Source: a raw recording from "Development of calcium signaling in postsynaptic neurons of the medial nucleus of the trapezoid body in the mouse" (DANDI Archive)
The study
The authors image calcium in neurons of the medial nucleus of the trapezoid body (MNTB), an auditory brainstem relay in which each neuron is driven by one giant glutamatergic synapse, the calyx of Held. Slices come from mice aged one day to three weeks, spanning hearing onset at about day 12, and receive transmitter receptor agonists or trains of electrical stimuli.

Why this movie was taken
It is one of many recordings comparing ages and stimuli, not chosen for what it shows; it may be uneventful. This slice is from a postnatal day 14 mouse (sex unrecorded), stimulated at 50 Hz; its session also has 10 and 100 Hz movies. Stimulus times are not stored. Widefield GCaMP fluorescence brightens as calcium rises. Left: fluorescence, fixed contrast, not corrected for bleaching. Right: dF/F against each pixel's running 40 s median, linear trend removed (dark grey none, black -1.9%, white +5.6%); slow or sustained changes are suppressed. Paired light and dark edges there suggest movement; horizontal bands or uniform shifts may be optical. The 97 frames span 0 to 192.2 s, about 2 s apart (every second raw frame of an excerpt, pixels binned 4x4), so brief events can be missed. No motion correction; scale not recorded; orientation may be rotated or mirrored.

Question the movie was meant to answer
Does calcium in MNTB neurons change during 50 Hz stimulation at this age and, if so, where, when and by how much?

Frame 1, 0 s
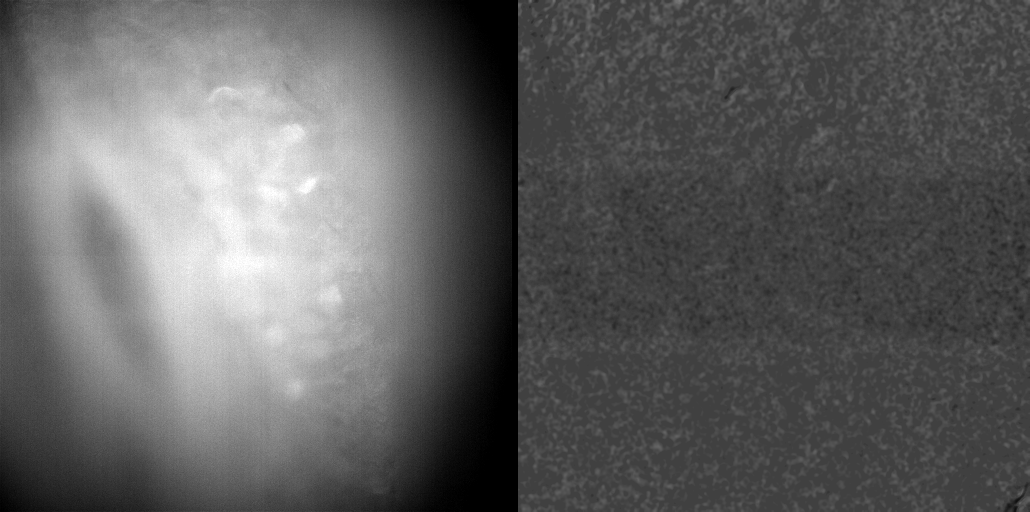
The MNTB neurons in this slice are glycinergic relay cells. Each is normally driven by a calyx of Held, the giant terminal of a globular bushy cell axon arriving from the opposite cochlear nucleus through the trapezoid body. Glutamate from the calyx opens AMPA and NMDA receptors, and the resulting depolarisation and spikes open voltage-gated calcium channels; buffers, pumps and intracellular stores then bring calcium back down. In other work, synapses around hearing onset lose NMDA current and gain faster AMPA receptors and potassium currents, so at day 14 each spike may admit little calcium. The 50 Hz train, well within what a mature calyx can follow, tests whether that entry outpaces clearance.

The neurons appear to be at rest, with no soma-sized calcium rise above their running baseline. A loose group of compact bright profiles, probably GCaMP-expressing cell bodies, stands out from diffuse neuropil and out-of-focus fluorescence; their brightness may reflect expression or depth as much as calcium. The broad dF/F band crosses tissue regardless of cells and is probably optical, while the small paired edge beside one upper profile suggests slight movement. The blurred dark strip flanking the group could be a stimulating electrode's shadow, though a vessel or tissue gap is possible.

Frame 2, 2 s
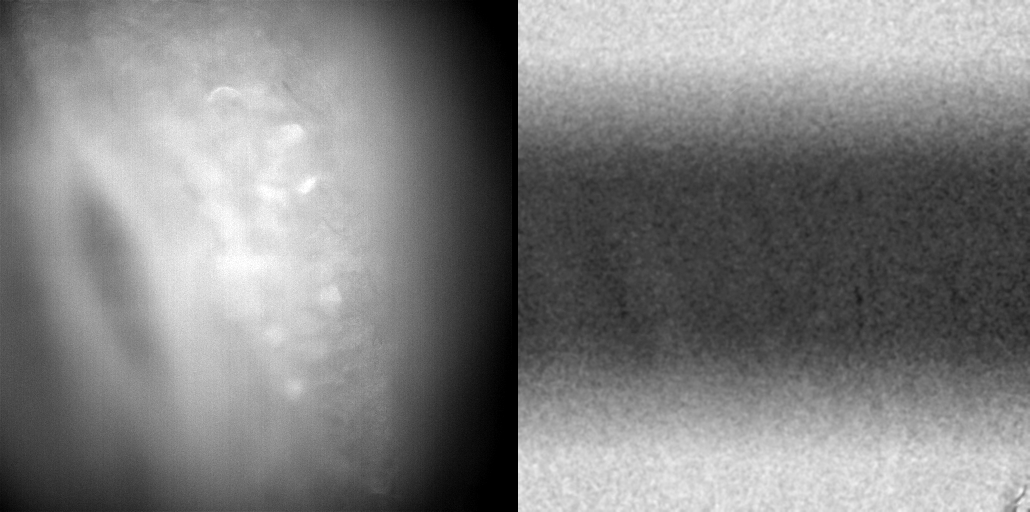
The MNTB neurons show no calcium response that can be separated from the background over these two seconds. The brightening of about 4% lies in two straight-edged bands spanning the whole field, with nearly the same proportional size over tissue and over the dim margin where little tissue signal exists. Calcium entry driven by calyces could look broad in a widefield image of scattering tissue; in a postnatal day 8 slice from the same study, trains lift cells and neuropil together and only a few somata stand out further. Such a response should not, however, stop at camera rows or leave the middle of the nucleus untouched. The bands are therefore most likely a change in illumination read out row by row by the camera.

Most of the bright somata fall in the unchanged middle zone, where none rises above its neighbours, and the uppermost ones, at the band's edge, add no local peak of their own. Either the train has not yet begun, or any calcium entry is too small or too brief to register here; this frame cannot tell which.

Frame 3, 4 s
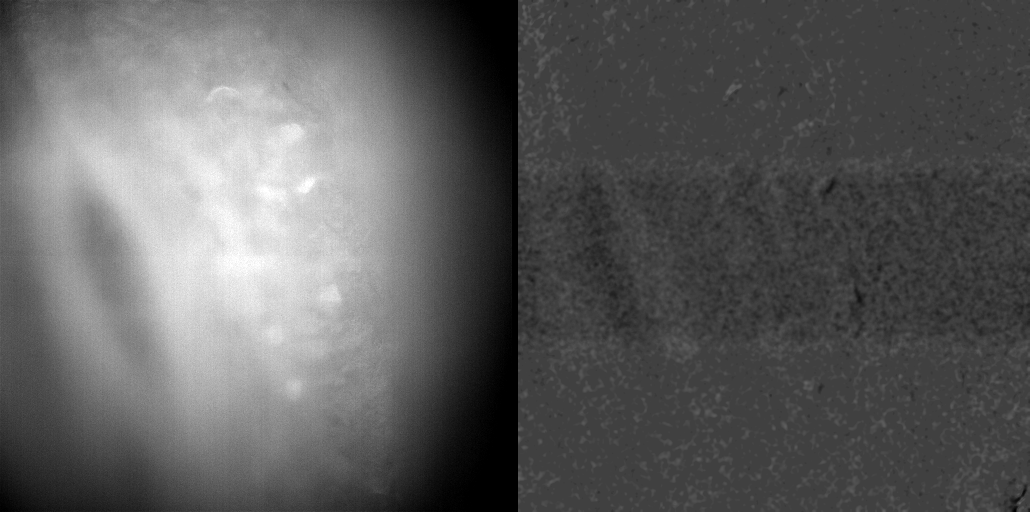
The MNTB neurons still show no calcium rise that can be assigned to cell bodies, and the fast return of the outer bands toward baseline is not calcium clearance. Tissue, cell group and nearly signal-free margin fell back together within two seconds along straight row boundaries. A GCaMP signal decaying as pumps and buffers removed calcium would follow the tissue rather than camera rows, so this supports the earlier reading of an illumination or readout change.

What remains at the cells is small and edge-like. Thin dark slivers hug the sides of two bright somata, and the uppermost crescent-shaped profile carries a faint bright margin; the dark strip flanking the group has a similar weak light-dark pairing. A slight shift of the slice relative to its running baseline explains these better than calcium falling in part of a soma. Whether calyces have been driven at 50 Hz yet cannot be told from this frame.

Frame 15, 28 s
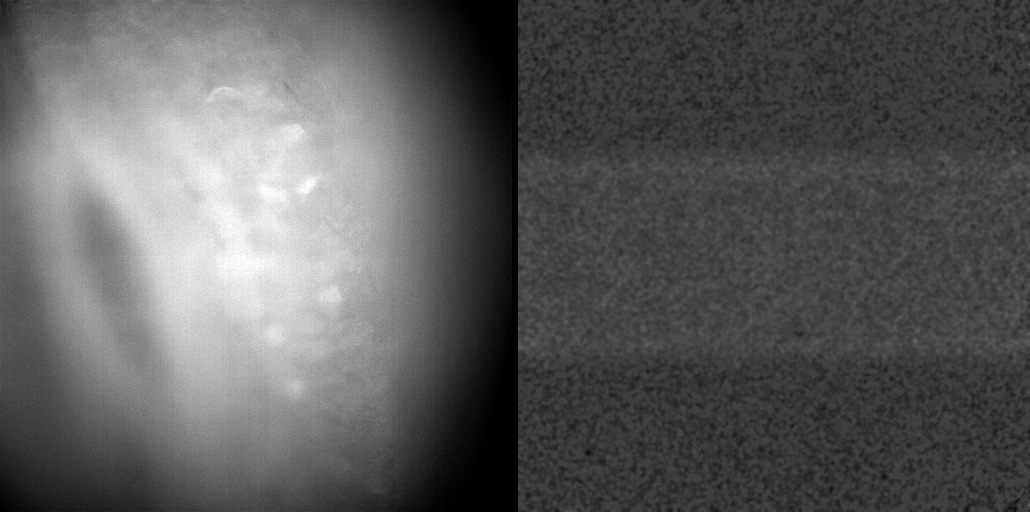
One MNTB neuron starts to brighten while the rest of the group shows no calcium transient. The second-lowest bright soma gains roughly a fifth in fluorescence over its surroundings by 28 s, whereas its neighbours hold level or fade slightly. The climb is slow and small, with no abrupt onset such as a 50 Hz train would be expected to give, so a slow rise in that cell's calcium and a local change in its position or focus are both possible.

The outer bands brighten by several percent near 12 and 24 s and drop back between, always across cells, neuropil and the dark margin alike. This recurrence strengthens the illumination or readout explanation, since calyceal input would not respect straight camera rows.

The light-dark edges on the cells, clear at 4 s and 8 s, shrink to a faint rim on the uppermost crescent-shaped cell by 16 s and are gone by 28 s. The slice probably shifted early and then settled near its baseline position.

If the 50 Hz train ran here, any brief somatic calcium rise stayed within the noise, decayed between samples, or was lost under the bands. The neurons may equally not have been stimulated yet.

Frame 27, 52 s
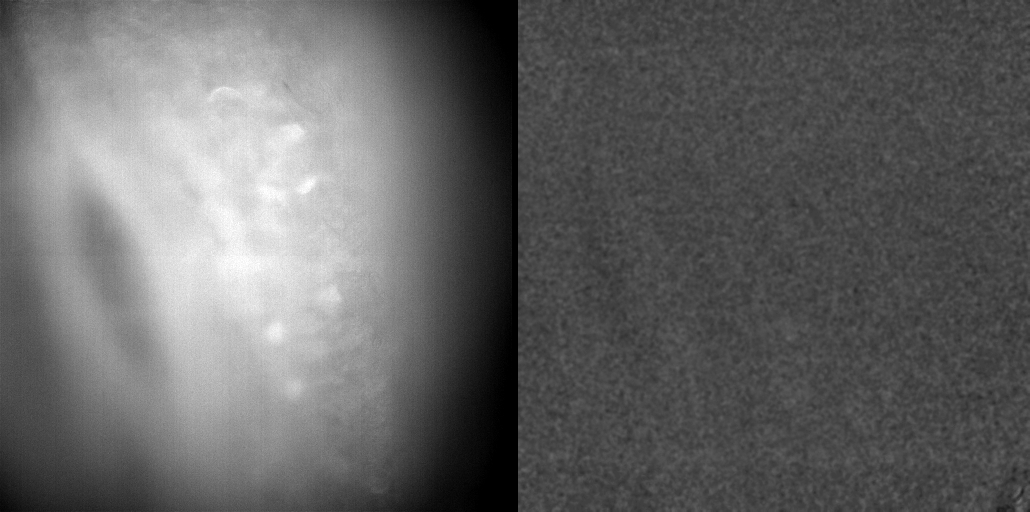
One MNTB neuron brightens strongly and alone. The second-lowest bright soma gains about another 45% over its surroundings between 28 and 52 s, fastest from 40 to 48 s, while the somata above and below it fade slightly. Its apparent area stays about constant and its centre of brightness moves by roughly a tenth of its width. Simple sharpening should have shrunk it, and drift of the whole slice should have changed its neighbours too. A slow calcium rise in this one cell is therefore plausible, perhaps from damage or sustained depolarisation, but a local movement bringing the cell into view is not excluded. A gradual rise in one cell over more than 20 s is unlike the field-wide, seconds-long responses to trains in younger slices of the same study. The running median hides most of it, leaving local dF/F peaks of only about a quarter percent.

The outer zones fall more than 1.9% below baseline at 32, 36 and 40 s, rebounding between, with cells, neuropil and nearly signal-free margin moving together. The field is almost even by 44 to 52 s, as expected if lamp flicker drifts in phase against the camera's row readout.

The other central somata show no distinct response, so whether the calyces were driven at 50 Hz remains unknown.

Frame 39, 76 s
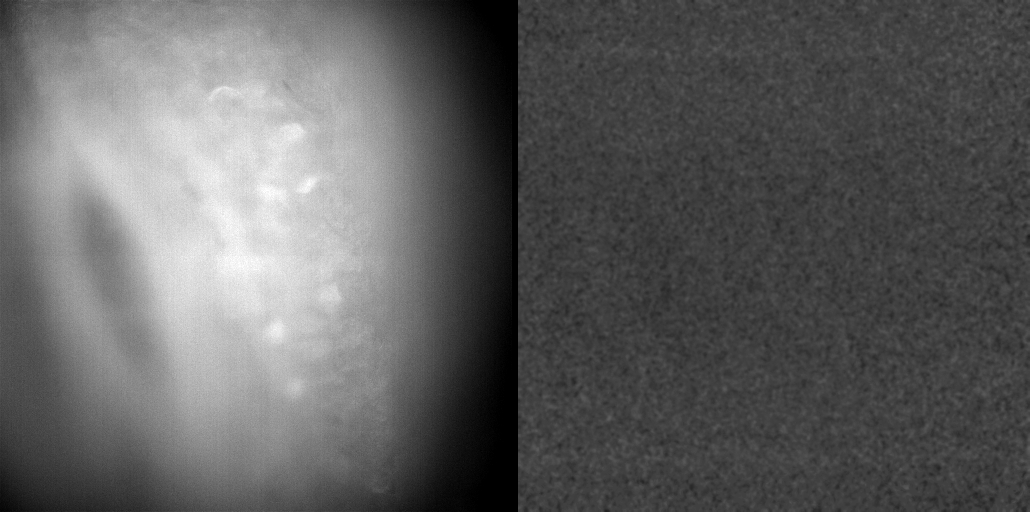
The second-lowest bright MNTB neuron holds its raised fluorescence, while no soma shows a transient in dF/F at any sampled moment. Its slow climb has reached a plateau with no decay by 76 s, which suits a lasting change in that cell's calcium or position rather than a brief train followed by extrusion. The other somata in the middle of the group stay level with the neuropil around them, outside the strongest outer bands, so they give the cleanest test of a calyx-driven response.

The outer zones dip at 56 s, fall much further at 60 s and recover by 62 to 64 s. Cells and nearly empty margin move together, which again points to illumination or readout. The slight darkening of the whole field around 72 s follows no cell either.

If calyces fired at 50 Hz here, each cell's calcium load was too small to detect, cleared between samples, or so gradual that the running median hid it; the train may equally have fallen outside this interval.

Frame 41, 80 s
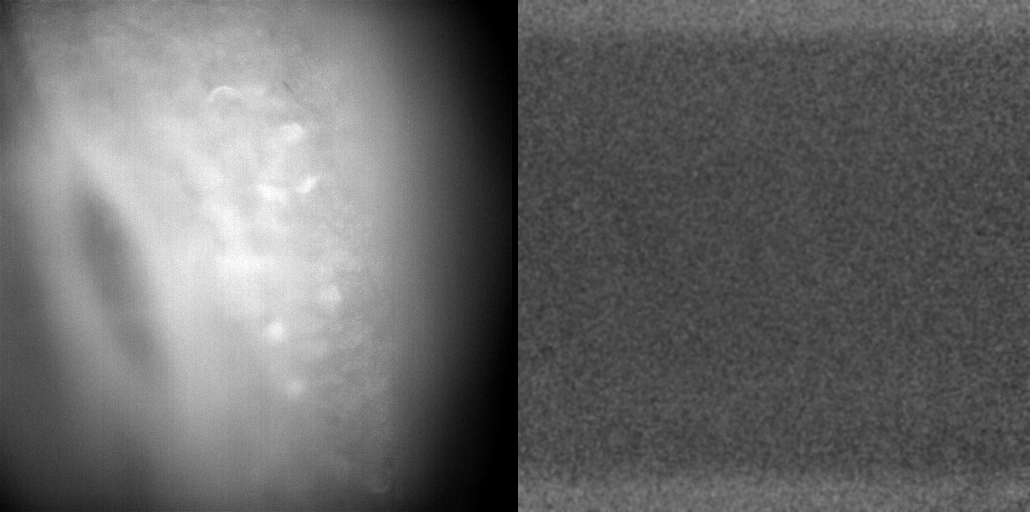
The MNTB neurons show no detectable calcium response over these four seconds, and this is a cleaner test than most earlier ones. The brightening outer bands, building from 78 to 80 s, stay beyond the whole cell group, so even the uppermost arc-shaped cell and the lowest somata lie in the evenly lit zone. None leaves a soma-shaped peak in dF/F, and each keeps its outline and its contrast with the surrounding neuropil.

The middle of the field does lift by about a quarter percent by 80 s, with cells, neuropil and nearly signal-free margin rising together. A broad calcium rise would not have to be sharply soma-shaped in this kind of image, so evenness alone cannot exclude one, but the lift is no larger than the field's earlier fluctuations.

In a postnatal day 8 slice from the same study, trains raise the whole field by about 3 to 10% within seconds and a few somata further still. Nothing near that size occurs here. Either the calyces were not being driven, or the calcium entering per spike was too small to accumulate visibly.

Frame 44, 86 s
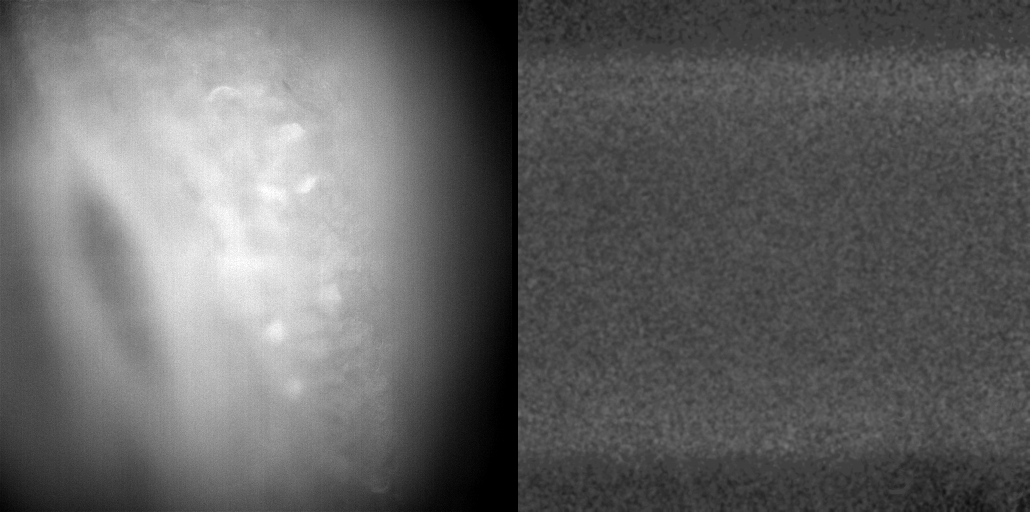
The MNTB neurons still show no calcium rise of their own. The deep fall at 82 s, which mostly reverses by 86 s, is unlikely to be a cellular event. It takes in the uppermost arc-shaped cell and the lowest soma together with the neuropil and nearly signal-free margin at the same level, and it retreats outward along straight rows. Neurons recovering from a calyceal train would dim only after first brightening, and neither the cells nor the field did.

The somata in the middle of the group escape the fall. Their zone lifts slightly at 82 s, but evenly through cells and surroundings, by less than half a percent, and leaves no soma-shaped residue.

If these cells were driven at 50 Hz, small loads per spike are one plausible reason for the silence: in other work, maturing MNTB neurons fire very brief spikes, shortened by Kv3 potassium currents, which limit calcium channel opening. This interval cannot separate that from absent stimulation.

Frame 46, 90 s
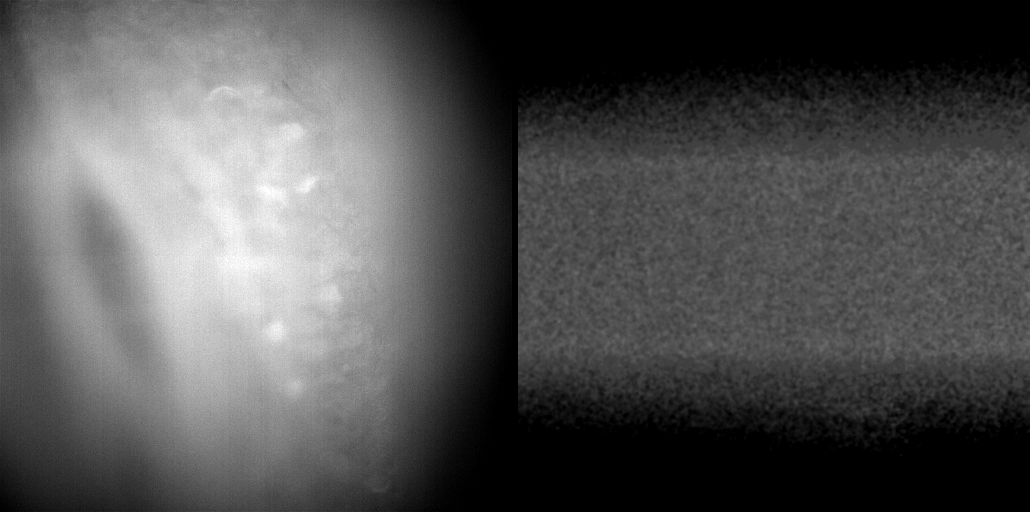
The MNTB neurons again show no calcium change of their own, although the dimming now reaches further into the cell group. From 88 to 90 s the fall advances inward from both sides, taking in the uppermost arc-shaped cell, then partly the soma just below it, and the lowest soma. Each cell dims with the neuropil at its own level and keeps its outline. A calcium event would have no reason to close in on the nucleus symmetrically, and a spreading depolarisation should brighten GCaMP rather than dim it, so changing illumination or readout remains the likelier cause.

The central somata stay in the zone that escapes the fall. Fluorescence there is no higher at 90 s than at 84 or 86 s, so the faint dF/F lift comes mainly from the running baseline and needs no calyceal drive. A small response in the outermost cells could be buried under the larger fall, leaving the central somata as the only fair test here.

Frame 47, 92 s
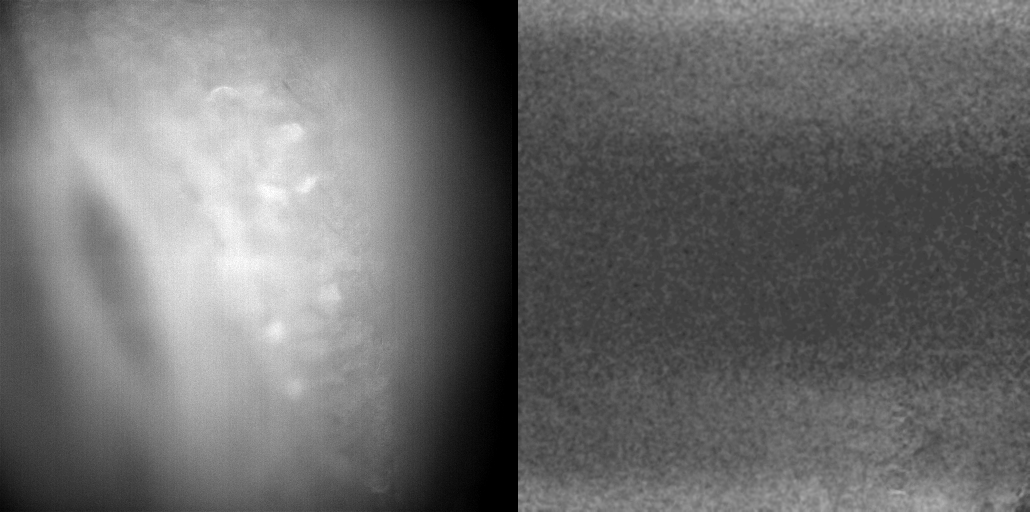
The central MNTB neurons dim together with the tissue around them, and none brightens as a driven neuron should. Between 90 and 92 s fluorescence falls about 0.7% across the central somata and neuropil, and less in the dim margin, a step larger than most of the zone's fluctuations so far. GCaMP would brighten if calyces were loading these cells with calcium, so this small, unselective fall is more likely optical; one sample cannot show whether it will last.

The outer zones do the opposite. Within two seconds the rows holding the uppermost arc-shaped cell and the lowest soma swing from deep dimming to slight brightening, together with the nearly signal-free margin. That is again illumination or readout, not calcium re-entering cells.

Beyond the lowest soma, textured tissue near the edge of the lit slice carries fine paired light and dark flecks and a weak, diffuse lift that is less row-like. The tissue has not measurably moved since 90 s, so the flecks may arise from the running baseline. A small neuropil calcium rise is possible there, but one sample cannot separate it from uneven light or focus.

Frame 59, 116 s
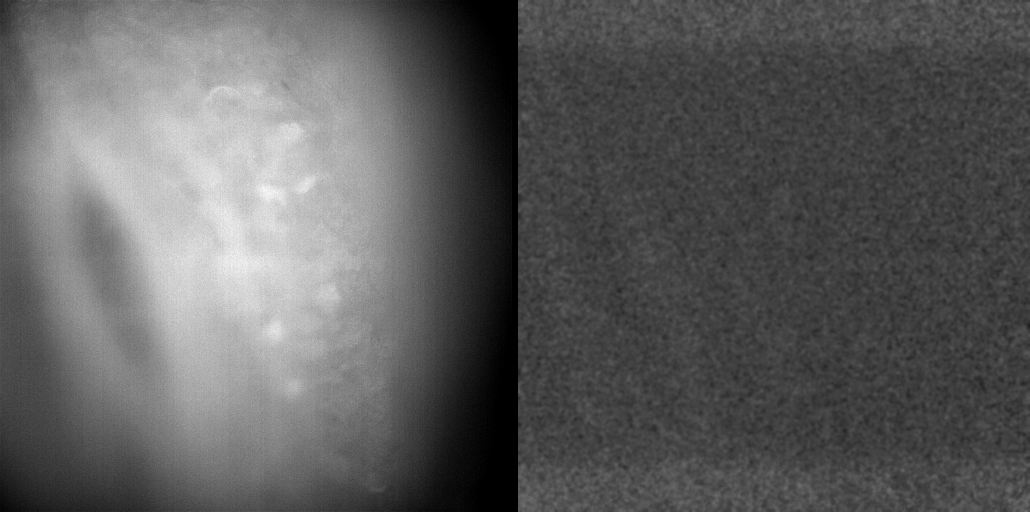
The MNTB and its surroundings lose fluorescence together, and the slice moves, in the largest sustained field-wide change so far. The central cells and neuropil fall from about 0.6% below their 90 s level at 92 s to nearly 3% below by 102 s, then stay low to 116 s; the dim margin falls less, roughly in proportion to its brightness. The tissue jumps by about a twentieth of a soma's width between 92 and 96 s, then creeps sideways through 116 s. The dark flanks of the strip and the bright patch beyond the lowest soma fade from dF/F by 108 s because the running median absorbs the change, not because the tissue recovers.

Calyceal calcium entry should brighten these cells, and no soma does so abruptly; most fade slightly, including the second-lowest one that had brightened earlier. A change in focus or illumination path is the simplest cause. A postnatal day 7 slice driven at 100 Hz, recorded over the same span, begins a field-wide rise of about 6% at 96 s, so the train may have fallen near here. Activity-dependent swelling, a source of optical signals in other slices (PMC3585794), is therefore possible, but stimulus timing is unknown and nothing here separates it from drift.

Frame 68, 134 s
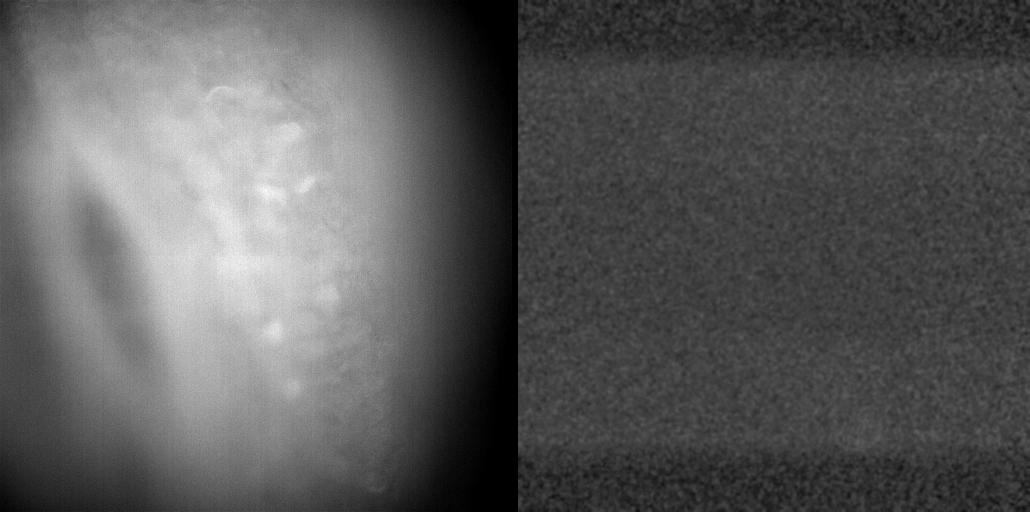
The MNTB neurons show no calcium transient over these 18 seconds, and their fluorescence stays at the lowered level reached after 92 s. The central somata and neuropil drift down only a few tenths of a percent more, so whatever dimmed the field has not reversed. The tissue still creeps sideways, more slowly than before, and several somata, including the one below the arc and the lowest one, fade a little against their surroundings. Continued slow movement explains this better than calcium falling in each cell at once.

The outer bands dip at 118 s, brighten to 122 s, darken at 124 s, brighten again by 128 s and darken at 134 s, but the whole cell group stays inside the gentler middle zone, which changes with cells and nearly empty margin alike.

At 134 s a faint rounded patch, only about a quarter percent above its rows, brightens in the textured tissue beyond the lowest soma. It looks wider than the bright somata and matches no distinct cell. Movement, an out-of-focus particle or a deeper neuron could each produce it. No response to 50 Hz input is established.

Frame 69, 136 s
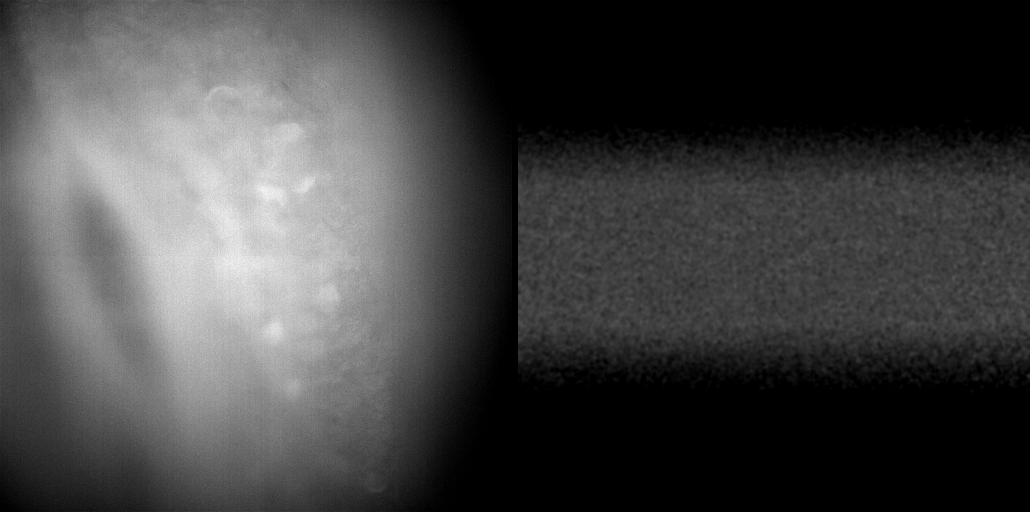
The MNTB neurons show no calcium rise of their own, and fewer of them can be judged than two seconds ago. The outer dimming has moved sharply inward, so the uppermost arc-shaped cell and the lowest soma now lie below the -1.9% display limit along with their neuropil and the nearly empty margin. A fall this fast, ending along the same rows on and off the tissue, is again illumination or readout; extrusion of a calyx-driven load would dim only cells that had first brightened.

The central somata stay level with their surroundings and keep their outlines, so no 50 Hz load is building up there. The somata bordering the zone, just below the arc and just above the lowest soma, dim only with their rows.

The faint ring-like patch seen at 134 s now lies inside the clipped zone, so whether it persists, as a drifting particle or deeper neuron might, cannot be judged.

